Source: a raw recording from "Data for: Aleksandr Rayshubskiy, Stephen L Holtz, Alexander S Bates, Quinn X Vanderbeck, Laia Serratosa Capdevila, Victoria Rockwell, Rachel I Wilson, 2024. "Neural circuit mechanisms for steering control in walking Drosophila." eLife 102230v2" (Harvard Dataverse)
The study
The paper concerns neural circuits for steering in walking Drosophila. This part of the deposit holds 177 two-photon trials of the central complex, from four experimental and four control flies. Pump puffs (presumably ATP) were apparently meant to activate P-EN1 neurons through the ATP-gated channel P2X2; controls apparently lack the P-EN1 driver.

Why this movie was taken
It is trial 6 of experimental fly 19, one recording of many and not chosen for what it shows. The fly is alive, inferred to be tethered on a ball; walking is not shown. From file labels, GCaMP6f is inferred in E-PG compass neurons and P2X2 in P-EN1 neurons. Top: green, channel 1 (inferred GCaMP6f, brighter when calcium rises); magenta, red detector, source unknown. Bottom: green dF/F of the same field, black-red-yellow-white for 0 to 3.3, relative to each pixel's 20th percentile. 250 frames, 0.242 s apart, cover 0 to 60.5 s. Inferred puffs: 3.8, 14.0, 25.9, 36.5, 43.4 and 54.1 s; substance, dose and site unrecorded. Each frame averages 3 volumes of 16 planes, so depths overlap. Smoothed, not motion-corrected: brain movement can change dF/F. Neuropil unnamed (possibly the ellipsoid body, seen obliquely); orientation and scale unknown.

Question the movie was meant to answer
Where is the green calcium signal over time, and does it change in place or strength around the puffs?

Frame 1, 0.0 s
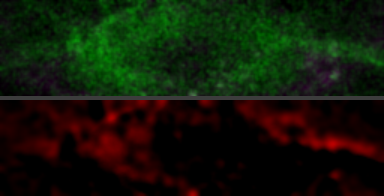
The filmed cells are probably E-PG compass neurons. In other work, each E-PG neuron samples one wedge of the ring-shaped ellipsoid body and sends its axon to the protocerebral bridge and gall. Mutual excitation and broad inhibition normally confine their activity to one "bump" whose position tracks the fly's heading. P-EN neurons receive E-PG input in the bridge together with turning signals, and project back to the ellipsoid body with an offset, pushing the bump around the ring as the fly turns. The puffs, presumably ATP opening P2X2 channels in P-EN1 cells, should test whether driving those cells displaces the compass without a real turn.

Before the first puff, baseline GCaMP6f outlines a broad neuropil around a dimmer centre, consistent with an obliquely viewed ring and its central canal, though its identity is unconfirmed. Calcium is only modestly above each pixel's own low level: a diffuse, patchy rise occupies one flank, and a narrower, stronger streak runs out along the opposite flank. No single compact bump stands out. The network may be weakly active, or overlapping depths may be blurring a bump. The thin streak follows an edge of the labelled tissue, so slight brain displacement could also produce it.

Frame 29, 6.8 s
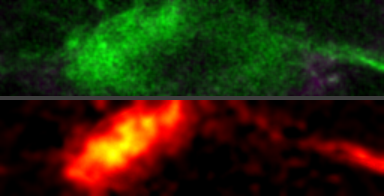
The compass network switches from weak, diffuse activity to a strong, localised bump within about 0.3 s of the first puff (inferred at 3.8 s), and the bump then changes sides of the neuropil. A weak patch low on the flank away from the exiting process appears near 1.7 s and has nearly faded by 3.4 s, so no firm bump precedes the puff. By 4.1 s calcium surges low in the flank beside the process and peaks by 4.6 s. At 5.3 s weaker foci share both flanks, by 5.6 s the far flank leads, and by 6.8 s the bump is strong there and stretches toward the upper arc. The brain is nearly still during this exchange, so movement cannot explain it.

One active sector with the rest quiet fits ring-attractor competition. P-EN1 drive through P2X2 could have recruited E-PG cells in that sector; in other work, activating P-EN neurons with light drives E-PG responses (PMC5440168). The bump probably travelled or was handed over once the drive waned, but a real turn or a startle response remains possible.

The earlier edge streak now looks like a neurite bundle: one strand brightens at 4.6 s with little displacement, so movement alone is unlikely.

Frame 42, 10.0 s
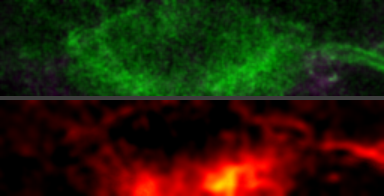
The activity bump reverses, then keeps moving around the neuropil although no inferred puff falls in this interval, so the compass probably also shifts with the fly's own turning or internal drive. It climbs to the edge of the upper arc at 7.0 s, then turns back, and by 7.8 s it has gathered toward the lower end of the far flank. It stays compact on that flank through 9.0 s, dims by 9.5 s, and by 10.0 s most of the flank is nearly silent while calcium is high along the lower margin, strongest toward the exiting process.

From 7.0 s the progression is one-way, slow and then abrupt, which suits P-EN cells handing E-PG excitation to neighbouring wedges while inhibition silences those left behind. The brief climb and reversal suggest that the bump can be pushed either way. P2X2 drive outlasting the puff is possible, but such movement makes the earlier puff-timed shift weaker evidence for stimulation.

The two foci at 10.0 s may be one broad bump cut by the field edge, or a transition blurred by averaging. The brain bobs by a few percent of the neuropil's length around 7.5–8 s but is nearly still at the handover, so displacement cannot account for the relocation.

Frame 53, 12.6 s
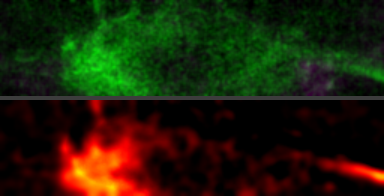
The compass network settles on one sector beside the exiting process, then abruptly hands activity to the opposite flank, again with no inferred puff. The two lower foci dim together through 10.7 s, and calcium then spreads up the near flank as the far focus fades, leaving one compact bump by 11.2 s. That extends the earlier progression around the neuropil. The bump weakens in place by 11.7 s, activity has begun on the far flank by 11.9 s, and by 12.1 s that flank is strongly active and the near one almost silent, an arrangement that holds at 12.6 s.

Such a switch fits ring inhibition letting one sector win. The upper arc stays quiet, so the bump did not pass that way, but the lower arc is cut off by the field edge: the bump may have jumped, or rotated quickly through wedges that are not imaged, perhaps during a fast turn. Large relocations evidently occur long after a puff, further weakening the case that the first was stimulus-driven.

In the exiting bundle, the strand that was bright with the near-flank bump dims with the switch, possibly because it carries that sector's neurites. The other strand's apparent brightening comes with a downward shift of the brain and is probably displacement.

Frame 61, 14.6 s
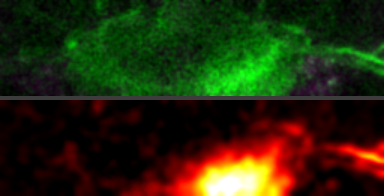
The compass network holds one sector steadily, then abruptly moves its activity to the opposite flank just after the second inferred puff (14.0 s). From 12.6 s the far-flank bump stays put, strengthening modestly by 13.4 s, and it is still strong at 14.1 s. By 14.3 s only faint calcium remains there, while a bump has formed low on the flank beside the exiting process. By 14.6 s the far flank is nearly silent, and the new bump is stronger than the one it replaced and spreads up the near flank.

The first puff was also followed by a surge on this flank at a similar delay of about 0.3 s, so a repeated destination strengthens the case for stimulation. In other work, activating P-EN neurons excites E-PG cells (PMC5440168). Here P-EN1 drive probably excites E-PG cells in this sector, with ring inhibition silencing the old one. A spontaneous switch or startled turn remains possible.

One strand of the bundle brightens with the new bump by more than the small brain shift can explain, so it probably carries neurites from this sector.

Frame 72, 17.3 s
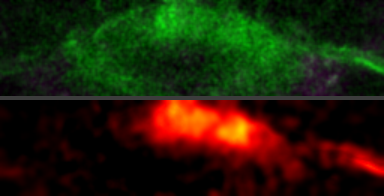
The compass network loses the strong bump that followed the second puff, passes through a weak, divided state, then carries a re-forming bump up the near flank onto the upper arc of the presumed ring. Calcium beside the exiting process is still high at 15.1 s, falls to about half by 15.6 s and is low by 15.8 s. At 16.0 s two faint foci remain along the lower margin, and by 16.3 s only the far one persists amid low, scattered signal. By 16.5 s weak activity returns on the near flank, by 16.8 s it spans that flank and the upper arc, and by 17.3 s it has strengthened into a broad bump on the arc, with two peaks, while the lower flank is quiet.

The decline over roughly 1.5–2 s after the puff, like that after the first, suits a brief P-EN1 drive that wears off. Ring competition probably then chooses a sector, and P-EN turning signals probably sweep it round. Since activity resettled on the far flank last time, the puff does not seem to fix the later position. A pause in walking could also weaken the bump.

The bundle strand bright during the surge dims with it, and a different strand brightens as the arc becomes active, supporting neurites from different sectors.

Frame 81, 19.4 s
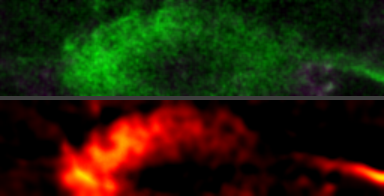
The compass network concentrates a broad, two-peaked bump into one very strong sector, lets it spread backward, then carries it onto the far flank without another inferred puff. By 18.0 s calcium is intense at the top of the arc while the second peak has faded, as expected if local excitation and ring inhibition let one sector win. By 18.5 s that bump has lost more than half its strength, and weak activity extends down the near flank. It regathers on the upper arc by 19.0 s, and by 19.4 s the far flank dominates, with fainter signal trailing back across the arc.

Unlike the 12.1 s switch, active tissue bridges the old and new sectors, suiting P-EN-driven rotation, though averaging could blend two positions. In other work, bump amplitude rises with turning speed (PMC5440168), so a brief turn followed by slowing may explain the surge and decline. A decline this abrupt without a puff weakens my earlier reading that post-puff declines mark P-EN1 drive wearing off.

The exiting bundle is bright at 18.0 s with the near flank quiet, so it probably carries neurites from the arc too. Its apparent brightness at 19.4 s coincides with a brain shift and says little about calcium.

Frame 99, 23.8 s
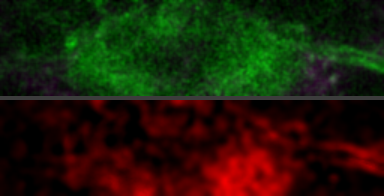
The compass network completes its move onto the far flank, holds that sector for about two seconds, then advances along the lower margin to the near flank at much lower strength. By 20.2 s the trailing activity on the upper arc has faded, leaving a compact, strong bump that stays through 22.4 s while dimming modestly, as expected if recurrent excitation sustains one sector. By 23.1 s most of that flank has fallen quiet and calcium remains mainly at its lower, inner end; by 23.8 s a weak, broad bump occupies the lower near flank, with a faint remnant behind.

The order from upper arc to far flank to lower margin to near flank repeats the direction seen around 7–11 s, so P-EN-driven rotation during a turn is plausible. The weaker bump may reflect slower turning or blurring between positions.

No inferred puff falls here, so the network reaches the earlier post-puff sector unaided, making that destination less diagnostic, although this visit is only about a third as strong as the surges after the puffs. The bundle seems to change from one strand to two as the brain settles back from a repeated downward shift, so this change is probably displacement rather than a switch between sectors.

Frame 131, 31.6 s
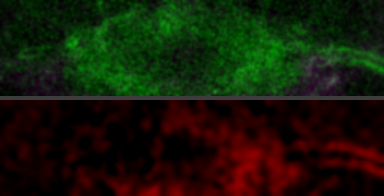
The compass network slides its bump down the far flank, throws it into the low near flank just after the third inferred puff (25.9 s), holds it there, then returns it. At 25.0 s a broad bump spans the far flank and upper arc; by 26.0 s it has moved to the lower far flank and is still there at 26.2 s. By 26.5 s calcium is intense low beside the exiting process, with a weaker tail on the lower far flank. The new bump peaks near 27.0 s and is still strong, the tail weaker, at 27.7 s.

All three puffs have now been followed by a surge in this sector, restoring some weight to stimulation even though the network also gets there unaided. P-EN1 drive probably recruits these E-PG cells, and ring inhibition then silences the rest, but a stereotyped startle turn would look similar.

By 28.2 s the bump is back on the lower far flank, perhaps as the drive wanes, and it stays strong there until 29.9 s. It collapses by 30.4 s, and only weak near-flank activity returns by 31.6 s, possibly a walking pause. The brain shifts by up to a tenth of the field's height here, producing thin edge signals and pushing part of this sector past the field edge, but far too little to explain these sector-wide exchanges.

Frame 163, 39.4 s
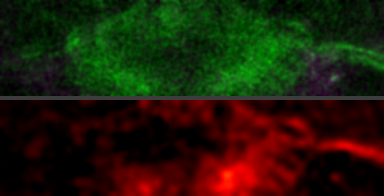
The compass network flickers between flanks, wanders up the far flank, nearly falls silent, then throws a strong bump into the low near flank after the fourth inferred puff (36.5 s). A modest bump first forms low on the near flank at 32.1 s. Calcium shifts to the lower far flank by 32.8 s and up toward the upper arc by 34.3 s, opposite to most earlier rotations, so the compass apparently moves both ways. At 35.5 s little remains, perhaps during a pause. By 36.4 s the bump is back on the lower far flank, too early to be an effect of the puff.

By 37.2 s the near flank is active, and by 38.1 s it is intense and the far flank almost quiet. The bump then climbs the near flank by 38.6 s and weakens, leaving a low focus with a faint far-flank one at 39.4 s. Four surges in this sector after four puffs strengthen the case for P-EN1 drive, although a stereotyped startle turn remains possible. Since the bump preceded the last three surges on the far flank, fixed-sector excitation and fixed rotation remain indistinguishable.

One bundle strand brightens with the near-flank bump while the brain is nearly still, again suggesting sector-specific neurites; the other strand's earlier brightness came with displacement.

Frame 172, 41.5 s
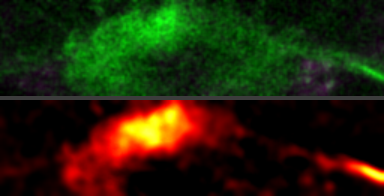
The compass network carries its activity from the near flank over the upper arc and onto the far flank, in a smooth rotation of about two seconds with no inferred puff. By 39.8 s the post-puff bump has weakened to diffuse near-flank signal; by 40.1 s calcium bridges that flank and the upper arc, and by 40.3 s the lower near flank is nearly silent. The bump is intense on the arc by 40.8 s, then its leading side spreads down the far flank by 41.5 s as the trailing side fades.

This direction matches the 18–23 s rotation. P-EN cells probably excite the next E-PG wedges while inhibition silences those behind, and the strengthening could reflect a faster turn. Late P2X2 drive is possible but seems less likely, over three seconds after the puff.

The exiting bundle again shifts to one bright strand while the adjacent flank is quiet, supporting neurites from distant sectors. A faint process on the opposite side at 40.8 s hints at a paired tract, though slight displacement could contribute.

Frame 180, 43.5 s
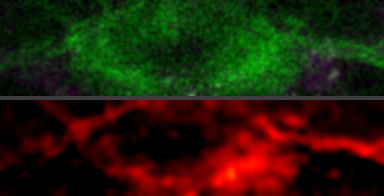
The compass network rotates its bump from the upper arc down the far flank, loses strength, then begins recruiting the low near flank around the fifth inferred puff (43.4 s). Calcium is intense on the upper far flank at 41.8 s, stretches down it by 42.3 s and fades to a weaker mid-flank focus by 42.8 s. At 43.2 s weak activity lies along the lower far flank and already appears on the near flank, which dominates by 43.5 s, though still modestly.

This continues the direction seen since 40 s, so P-EN-driven rotation, probably during a turn, could alone have carried the bump there. Because the handover starts at or before the puff, within timing and smoothing uncertainty, P-EN1 stimulation may at most be adding to it.

The neuropil and exiting bundle visibly shift together, down near 41.8 s and up from about 43.2 s, producing thin edge signals; the fly may be moving vigorously. The near flank's broad rise is less easily explained this way, and strand brightness has to be judged against this movement.

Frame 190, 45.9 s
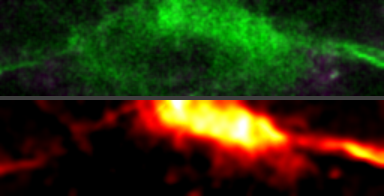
The compass network locks onto the low near flank for about a second after the fifth puff, then rotates its bump onto the upper arc. Calcium there climbs from modest to intense between 43.5 and 44.0 s while the lower margin and far flank fall quiet, as expected if ring inhibition suppresses the losing sectors. The bump stays put and peaks through 44.7 s, starts climbing by 45.2 s, spans the upper near flank by 45.4 s, and by 45.9 s fills the arc, with the lower near flank almost silent.

This pause within an otherwise continuing rotation suggests that P-EN1 drive briefly pinned the bump, and P-EN-driven rotation, probably during a turn, then resumed. The surge's strength alone is not diagnostic, because the bump on the arc is just as strong about 2.5 s after the puff.

The thin process on the opposite side brightens again with the bump on the arc, as at 40.8 s, strengthening the case for a paired tract carrying neurites from that sector.

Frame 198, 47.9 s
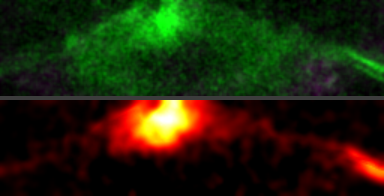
The compass network narrows its broad bump to the top of the arc, with no inferred puff, as rotation away from the near flank slows. By 46.2 s calcium is withdrawing from the arc's near-flank end. By 46.7 s the whole bump has weakened while faint activity reaches the far flank. A focus at the top outlasts the rest, sharpens by 47.1 s and becomes intense by 47.6 s, its edge spreading toward the far flank. By 47.9 s it is compact and slightly weaker.

This resembles the concentration at 18.0 s: local excitation and ring inhibition probably let one sector win. The dip and recovery could reflect a brief slowing and then renewed movement, or blurring between positions.

The opposite process fades by 47.6 s although the arc is most active, so my claim that it carries neurites from that sector now looks too simple; it may serve the upper near flank instead. The exiting bundle dims abruptly by 47.9 s as two strands appear, so slight displacement may contribute.

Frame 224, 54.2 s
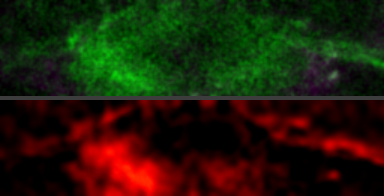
The compass network swings its bump from the top of the arc onto the far flank, back to the arc, then down the far flank again, with no inferred puff until 54.1 s. By 48.8 s calcium stretches along the upper far flank, and by 50.1 s it is intense there. It then slides back: at 50.3 s it spans the upper far flank and arc, and by 50.5 s it is compact and equally strong on the arc, where it stays at 51.0 s with the far flank almost silent. Such a reversal through adjoining wedges suits P-EN input pushing the bump both ways as the fly turns.

The second passage is weaker: activity spreads and fades through 53.2 s, then gathers on the lower far flank by 54.2 s, perhaps during slower walking. A faint low near-flank focus appears too close to the puff to attribute.

The opposite process has two strands: one brightens at 50.1 s with the far flank, the other at 51.0 s with the arc, while the brain sits in nearly the same displaced position. This suits strands carrying neurites from different sectors, and the process and the exiting bundle may be paired tracts, though the displacement sharpens their edges.

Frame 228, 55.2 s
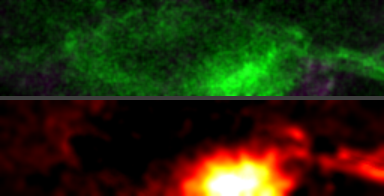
The compass network hands its activity to the low near flank within about half a second of the sixth inferred puff (54.1 s). At 54.4 s two weak foci of similar strength share the lower margin; by 54.7 s the far one has almost vanished while the near one is strong, and by 55.2 s it is broader and reaches the top of the dF/F scale.

One focus grows while the other fades, with no peak seen sliding between them. This suits P-EN1 drive tipping a competition that local excitation and ring inhibition then finish, although averaging could disguise a fast rotation and the field edge cuts off the lower arc through which it would pass. All six puffs have now been followed by activity here, which favours stimulation, but a stereotyped startle turn and the network's unaided visits remain alternatives. The bump again started on the lower far flank, so fixed-sector excitation and fixed rotation are still not separated.

In the exiting bundle only one strand gains calcium once displacement is allowed for, the strand that brightened in earlier surges here. A short curved process beside the upper near flank also brightens, possibly neurites of the recruited cells, though displacement may contribute to it.

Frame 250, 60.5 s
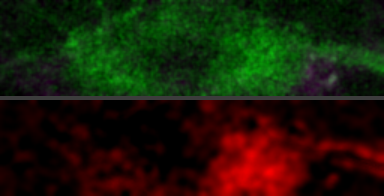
The compass network holds the low near-flank sector for about two seconds after the sixth puff, releases it upward in two attempts, then sinks into weak, divided activity. The bump weakens in place by 56.1 s and climbs to the middle and upper near flank by 56.9 s while still strong. By 57.3 s it has fallen to less than half that strength and spread back down, with faint far-flank signal; by 57.8 s it has regathered on the middle and upper near flank, with signal reaching toward the arc. This hold-then-climb resembles the fifth puff and suits P-EN1 drive pinning the bump before turning signals move it on.

The rotation stalls: by 58.8 s only weak foci remain on both flanks, the far one slightly stronger. The near focus leads by 59.5 s and outlasts it at 60.5 s, so ring competition probably continues at low drive, perhaps during a walking pause.

Activity has taken different routes after different puffs, so stimulation seems to set a transient position, not a lasting one. Control flies and walking records would be needed to exclude startle turns.

The curved process fades as the bump climbs, consistent with neurites from the lower sector, though displacement may contribute.

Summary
The filmed cells are probably E-PG compass neurons. Local excitation and broad inhibition normally confine their activity to one bump, while P-EN input, known from other work, moves it around the ellipsoid body (PMC5440168). Calcium began weak and diffuse (0.0 s), then mostly occupied one sector of a presumed ring at a time. The bump moved in several ways: it changed flanks abruptly near 12.1 s, rotated over the upper arc at 39.8–41.5 s, and slid back from far flank to arc at 50.1–50.5 s. Strong bumps also gave way to weak, scattered activity, as at 16.0, 30.4 and 58.8–60.5 s. After every inferred puff the low near flank became strongly active (by 4.1, 14.3, 26.5, 37.2, 44.0 and 54.7 s), then released the bump within roughly one and a half to three seconds. P-EN1 drive probably recruits E-PG cells there and inhibition silences the rest, but turning could produce similar shifts.

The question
The movie largely answers it. Calcium usually sits in one moving sector, with intervals of weak or divided activity. Around the puffs, both place and strength change: calcium rises on the low near flank after all six, usually within 0.3–0.7 s and as the far flank quietens. The brain shifts by up to a tenth of the field's height, but the surges persist when this is corrected. Unaided visits to this sector (10.0–11.7, 23.8 and 32.1 s) are weaker, reaching at most about 2.1 dF/F against 2.8 or more after each puff. In two other trials of this fly, all seven puffs examined were followed by the same surge; in one trial from each of two driverless controls, no sector changed consistently with the puffs, although one control's bump visited one sector repeatedly, unrelated to them. This favours P-EN1 stimulation. It does not settle causation: equally strong bumps occur elsewhere (45.9 s), the fifth handover starts by 43.2 s, and the substance, dose and walking are unrecorded. More controls, walking records and confirmed puff times are needed.

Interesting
1. The bump relocates both by apparent jump (12.1 s, 54.4–54.7 s) and by smooth rotation (39.8–41.5 s). Direct competition between sectors and P-EN-driven shifting may both operate. Confidence in true jumps is low to moderate, because averaging could hide fast rotation and the lower arc lies beyond the field edge. Faster imaging of the whole ring with ball tracking would test this.

2. The bump sometimes collapses and re-forms, sometimes moving on at once (15.6–17.3 s). Heading memory may be weak when network drive falls, or the fly may have turned meanwhile. The collapses are clear, their meaning uncertain. Comparing bump strength and position with walking speed and heading, with and without a visual cue, would test this.

3. Strands in the exiting bundle follow different sectors: one brightens mainly with the near flank (4.6, 14.6, 38.1 s), another with the upper arc (18.0, 47.6 s), and this holds after correcting for brain shifts. An opposite process also brightens with the arc (45.9, 51.0 s). They may be paired tracts carrying neurites from different sectors. Confidence is moderate for the bundle and low for the opposite process, because some apparent switches (12.1 s) are displacement. A stable reference label and single-cell tracing would test this.

